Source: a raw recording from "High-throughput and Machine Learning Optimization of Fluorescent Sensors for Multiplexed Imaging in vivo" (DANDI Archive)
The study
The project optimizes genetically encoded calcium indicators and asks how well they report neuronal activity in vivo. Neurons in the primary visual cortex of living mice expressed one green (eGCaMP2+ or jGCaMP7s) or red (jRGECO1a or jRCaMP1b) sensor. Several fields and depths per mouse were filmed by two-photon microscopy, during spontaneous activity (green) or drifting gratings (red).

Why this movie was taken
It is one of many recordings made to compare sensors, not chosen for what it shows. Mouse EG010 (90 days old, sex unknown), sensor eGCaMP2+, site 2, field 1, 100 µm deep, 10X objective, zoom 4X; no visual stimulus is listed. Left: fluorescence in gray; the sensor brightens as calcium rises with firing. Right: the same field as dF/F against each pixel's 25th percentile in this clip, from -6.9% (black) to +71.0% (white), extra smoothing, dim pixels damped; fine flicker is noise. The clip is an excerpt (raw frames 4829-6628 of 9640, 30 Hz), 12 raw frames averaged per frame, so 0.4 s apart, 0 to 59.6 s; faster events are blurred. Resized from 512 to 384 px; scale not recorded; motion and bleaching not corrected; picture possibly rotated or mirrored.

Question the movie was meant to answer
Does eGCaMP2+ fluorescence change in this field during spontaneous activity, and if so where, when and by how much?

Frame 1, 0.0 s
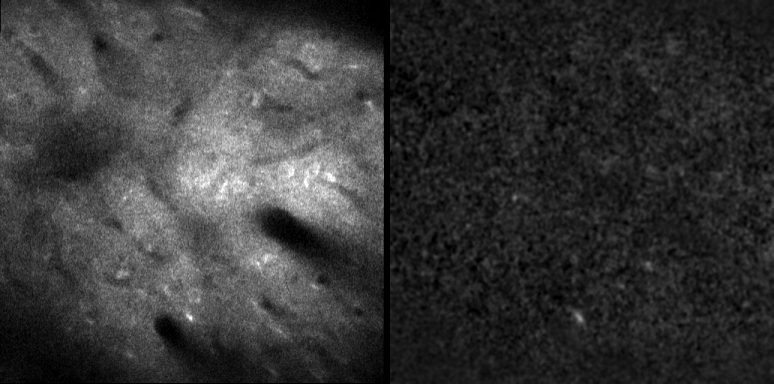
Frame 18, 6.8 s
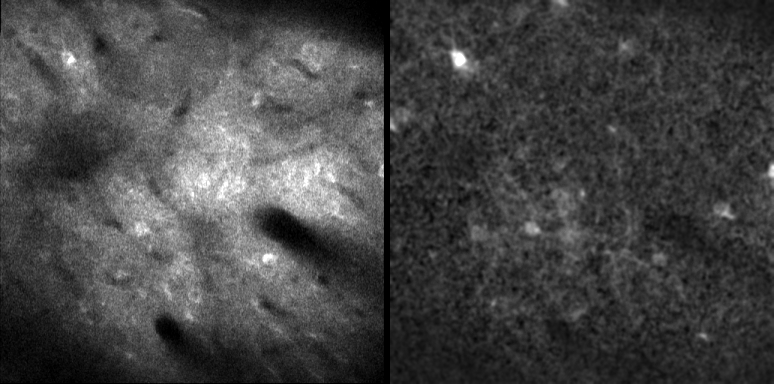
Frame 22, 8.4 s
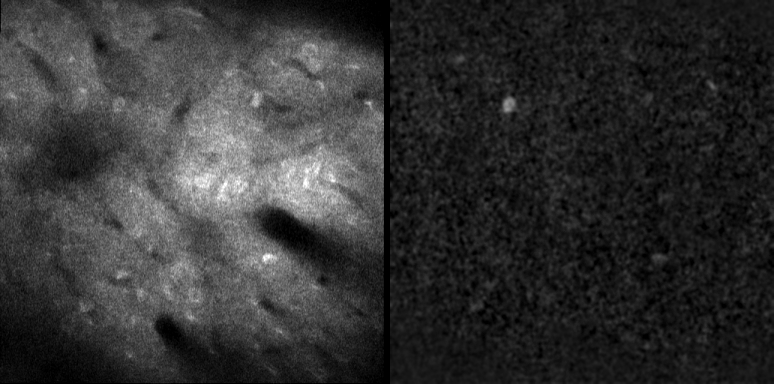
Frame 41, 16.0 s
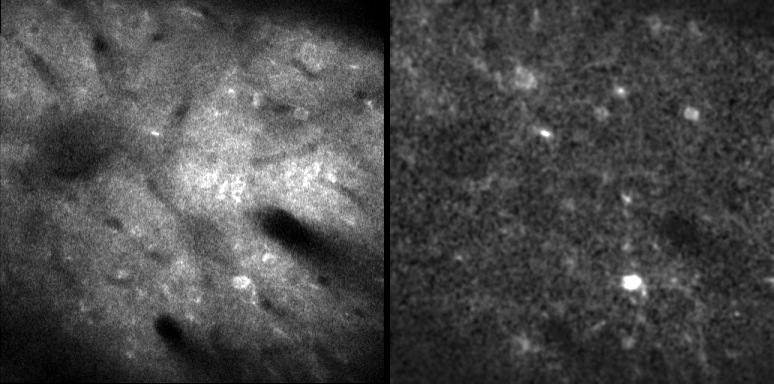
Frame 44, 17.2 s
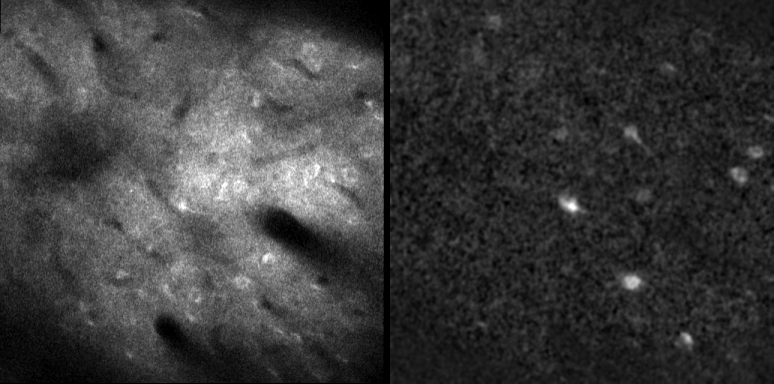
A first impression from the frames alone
One tiny hotspot flickers again and again at the same place, mostly while the network is quiet. Seen: a point-like rise, far smaller than a soma, appears at 0.0, 11.6, 30.4, 40.8 and 50.8 s at what looks like the same position within about a pixel of the contact sheet. At most of these times the surrounding neuropil and somata are near baseline. Random noise should not return to one place, and the notes did not link these spots. Inference: it could be a dendrite crossing the plane end-on and reporting a neuron outside the plane, a bouton or spine with its own activity, or an astrocyte microdomain if astrocytes express the sensor. The intervals seen (about 10 to 19 s) are upper limits because I compared only sampled frames.

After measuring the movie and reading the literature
Blinking spot often shares timing with distant specks
A tiny spot in the visual cortex of a living mouse lit up eleven times in a minute, and in eight of those a faint speck far away lit up too, so it is more likely one piece of a longer nerve fibre or a shared input than a point acting alone, though two or three flashes showed no distant match.

What cannot be settled comes first: without a z-stack or a traced process, nothing here shows that the spot and its distant partners belong to one cell, or whether it is dendrite or axon.

The spot itself is real. It returns to one place in 5 of 5 named frames and eleven times in 60 s, at irregular intervals of 1.2 to 16.4 s. It is about 3 px wide, rises 30-40% at its larger events, and the mean event is back at baseline within 0.8 s of its peak. None of 500 random sites crossed the threshold as often. Lateral shifts are too small to make it: global at most 0.24 px, local up to 0.58 px, and a steady bright point 8 px away stays steady. Shift in x does correlate 0.33 with the spot, but shifts explain only 11% of its variance.

The 'quiet network' part is not supported (p 0.07).

The spot is often accompanied. At 8 of 11 events one of two sites 200 and 254 px away rises above z 1.5, where shifted controls average 1.6 and never exceed 4. The nearer site was found again in 4 of 4 data splits, with held-out r 0.52-0.66. A neurite seen at several points explains this best, at about 60%. Against it, 3 of 11 events have no partner, including the strong one at 50.8 s; at z 2.5 only 3 of 11 have one; and no soma in the plane matches. The two sites were picked from this same movie, so the event counts are not independent evidence. Separate neurites with shared input, or partly local activity, remain open.

Processing: averaging 12 frames hides lags under 0.4 s and can merge events, so 'together' means within 0.4 s; resizing and smoothing limit the measured width. Neither would by itself make a fixed spot recur or a distant site match in withheld data. The excerpt is 1800 of 9640 raw frames, so the rate holds for this minute only.

Small recurrent spots occur in 5 of 5 other movies, though in one of them inverted sites outnumber them. Among 28 other small sites here, 8 have a distant partner above all their surrogates, so this is not special.

The record only describes the recording. The nearest paper opened, PMC6974354, already shows V1 tuft branches lighting together at r 0.92, and PMC12488484 shows boutons of one axon sharing most transients with some of their own. Nothing is left as new beyond one more example in one field, so I score it low.

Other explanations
1) Separate neurites with common input: about 20%; fits r near 0.6 and the mismatched events; not excluded without tracing. 2) Local spine or bouton activity, wholly or partly: about 15%; compact size and 3 of 11 events without a remote partner above z 1.5 fit; 8 of 11 with one speak against a purely local source; remote noise could hide partners. 3) Astrocyte microdomain: about 3%; the record says neurons express the sensor, and the mean event is at baseline 0.8 s after its peak; no literature test was made. 4) Motion, focus or noise artefact: about 2%; shift, gradient, constant-punctum, sharpness and random-site controls argue against it; axial motion is tested only indirectly.

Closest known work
Nearest: PMC6974354 (opened passages): in mouse V1 L5 tufts, sibling branches correlate at r 0.92 and branch-specific events are under 3%; some spine signals were not correlated with the dendrite. Same: separated neurite parts light together. Differs: reconstructed neurons; here r is about 0.6 and 3 of 11 events lack a partner. PMC12488484 (opened passages): boutons on one axon share most transients with bouton-specific ones; axon pairs above 0.7 taken as one neuron (ours fall below that); striatum. PMC6821494 (opened passages): motor cortex dendritic events mostly global, isolated ones rare. PMC6664352 (opened passages): review of calcium signals by compartment. PMC8211867 (abstract only): macaque apical dendrites. Left as new: nothing beyond one more example.

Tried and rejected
Spot leads network events: field z +0.27 at +0.4 s, circular p 0.14. Spot fires in network silence: p 0.07 at zero lag, one uncorrected 0.035. Regular pacing: CV 0.76, ten intervals. Uniqueness: it ties for most events among 51 recurrent sites, but 29 are small; 12 of 28 other small sites have a distant partner above r 0.5, and 8 of 28 exceed all of their own 21 surrogates, so remote partners are not special to it, and some of these may be network events. In-plane soma as source: none found. First scripts failed or printed nothing; replaced. One search was refused for quota, so astrocyte literature was not searched.

